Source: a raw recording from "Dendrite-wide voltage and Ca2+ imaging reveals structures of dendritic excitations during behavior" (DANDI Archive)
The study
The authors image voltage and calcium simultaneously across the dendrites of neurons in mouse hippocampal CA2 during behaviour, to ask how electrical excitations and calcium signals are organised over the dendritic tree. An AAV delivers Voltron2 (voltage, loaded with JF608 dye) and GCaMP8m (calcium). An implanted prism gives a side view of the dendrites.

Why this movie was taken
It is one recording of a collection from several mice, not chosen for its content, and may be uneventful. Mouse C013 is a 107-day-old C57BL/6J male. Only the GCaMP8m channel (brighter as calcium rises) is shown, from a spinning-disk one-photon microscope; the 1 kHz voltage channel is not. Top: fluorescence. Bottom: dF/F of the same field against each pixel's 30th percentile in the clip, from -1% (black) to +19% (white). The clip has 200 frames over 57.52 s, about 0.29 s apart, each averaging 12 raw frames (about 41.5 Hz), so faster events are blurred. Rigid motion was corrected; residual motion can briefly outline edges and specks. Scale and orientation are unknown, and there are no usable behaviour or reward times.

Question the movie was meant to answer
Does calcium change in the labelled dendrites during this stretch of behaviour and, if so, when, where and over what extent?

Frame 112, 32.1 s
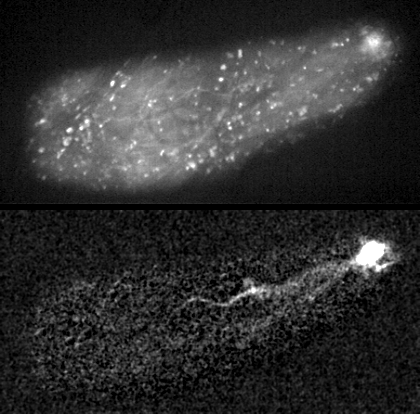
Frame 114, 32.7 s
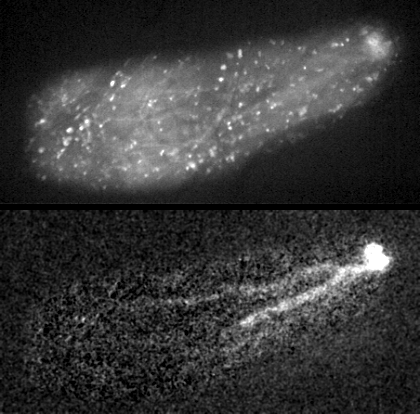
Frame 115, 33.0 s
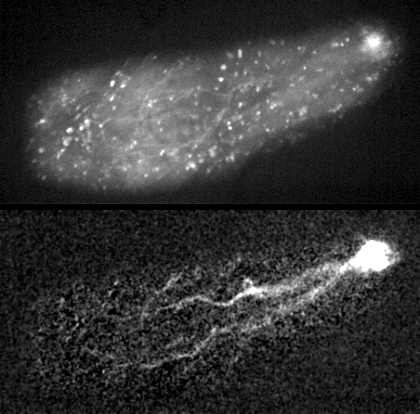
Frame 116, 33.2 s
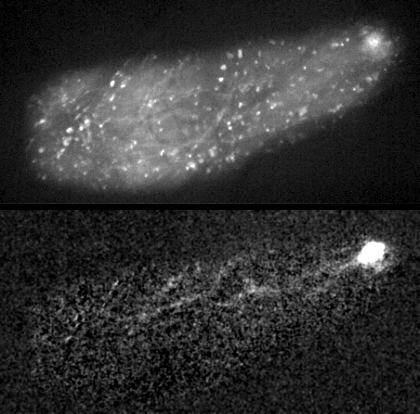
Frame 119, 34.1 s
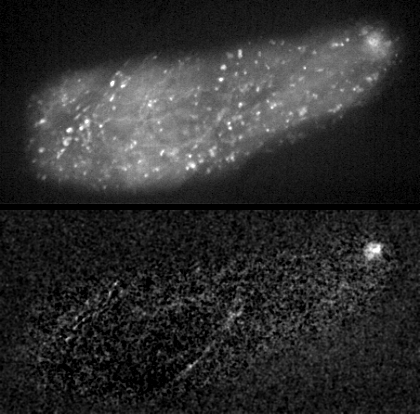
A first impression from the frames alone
Successive bursts of one soma seem to load different dendritic branches. The frames show the same upper dendrite filling at 32.1, 33.0 and 34.7 s. Its far continuation is clear only around 33.0-33.2 s, and the lower dendrite follows different far courses at 32.4, 33.0 and 34.7 s. Back-propagation is known to enter sister branches unequally, so burst-by-burst choice among CA2 branches in a behaving animal is plausible. That one cell owns all these branches is inference: a second overlapping cell fires in the same period, and tissue displacement grows after 34 s.

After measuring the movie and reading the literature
Dendrite "switching" is probably several overlapping neurons
Different thin dendrites do light up at successive flashes of one cell body, but one of the three also lit up once while that cell body was silent, so overlapping neurons are a likelier cause than one neuron choosing among its branches, although this was not proven.

What could not be tested comes first: no 3D trace, no 1 kHz voltage and no other clip of this mouse were available, so which cell owns each dendrite is inference.

The changing pattern is real. An upper sinuous dendrite brightens clearly in 5 of 6 flashes of soma A and weakly in the sixth, whereas three lower courses appear selectively, at 113, at 115 (with 117) and at 121, with 8 to 15 SD contrast. A fixed share of the upper dendrite's signal does not fit (chi2 with 4 d.f. 27 to 67). Retracing in quiet frames does not reproduce the lines, though the course at 121 is the least secure. In-plane displacement within 0.14 px is too small to explain them; axial shift was not measured.

The claim that one soma chooses among these branches is not supported. One of the three courses, seen at 32.4 s, had lit 18 s earlier, at frame 50, while fitted somata A and B were silent (0.00 and -0.01). The two strips correlate at 0.69, the best match of all other frames (quiet mean 0.01, SD 0.13). That dendrite belongs to another neuron, or made a local event. Two further frames of 200 show clear dendrites without a fitted soma, and soma B, 10 px from A, has its own two dendrites.

The sister movies show how ordinary overlap is: in 4 of 5, neighbouring neurons with parallel or crossing dendrites are active at different times. In rec_16245453 two adjoining trees alternate. Projecting such trees into one one-photon image, and averaging 12 raw frames (0.29 s), would produce apparent switching. I put this at about 70%.

Several measurements go the other way. Two of three courses never appear without A. The other appearances of the 32.4 s course fall within A's active period, so it is not independent of it. Soma A probably kept firing at 113: it stays at 1.12 there but falls from 0.81 to 0.11 after the isolated event at 190. No third soma was found. In 1 of 5 sister movies, rec_16245456, branch ratios vary in an apparently connected tree: outer branch 2.5, 2.6 and -0.1% with the upper branch at 10.4, 9.6 and 11.0% (frames 59, 149, 67). That is a cleaner lead, although overlap was not excluded there either.

The nearest opened work is in vivo CA3 imaging showing greater distal independence (PMC13475495), and slice work showing unequal sister-branch calcium (PMC8979587). The source preprint was not readable. Nothing new is established here.

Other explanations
1. One cell A whose bursts enter sister branches unequally (about 0.15). For: L115 and L121 appear only with A; L115 absent at 112 and 121 at similar U; variable ratios in rec_16245456. Against: L113 at frame 50 without A; overlap of cells is common in this dataset.
2. Local dendritic spikes in A's own branches (about 0.12). Fits L113 alone at frame 50 and UC/U2 holding at 116 while U halves. Against: no evidence that L113 joins A. It would not be soma bursts choosing branches.
3. Tissue movement or focus (about 0.03). In-plane excluded by; axial not measured directly. Motion plausibly explains the upper-left speckles (inference).
4. Noise or path selection: rejected for L113, L115 and UC; L121 exceeds its null (3.0 versus 1.9) but is the weakest.
5. Event size: could explain UC, which appears at the largest event (115); does not explain L115 at 117 with smaller U than at 112 or 121.

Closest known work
Nearest opened: PMC13475495 (passages), CA3 pyramidal cells in navigating mice: proximal dendrites follow the soma, distal ones are more independent, two types of dendritic calcium spike, highly local activity rare. Same: event-by-event dendrite/soma calcium variation in hippocampus in vivo. Differs: CA3, identified cells, no burst-by-burst map across sister branches in the passages read.
PMC8979587 (passages opened), cortical L2/3 slices: back-propagating spikes evoke calcium in some branches but not sister branches. Differs: fixed by branch structure, known cell, in vitro.
PMC6107665 (abstract only): awake Purkinje dendrites, events spatially heterogeneous within and between complex spikes.
PMC4270080 (abstract only): dendritic Na+ spikes in CA2.
Left as new: nothing established here. Burst-to-burst switching among CA2 branches would be a new case, but ownership is unproven.

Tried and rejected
In-plane motion. Noise and path selection. Fixed scaling with the upper dendrite. Display clipping: the somata were measured in the top panel, 0.02% saturated at the tip. A third soma for L113: none found at frame 113 (largest residual 6.2 raw units, inside soma A). My own argument that A did not fire at 113: withdrawn after comparing with decay after 190 and 128. The U2 hit at 107 is a separate dendrite without a soma. The L119 diagonal (3-4 SD) was set aside as weak.

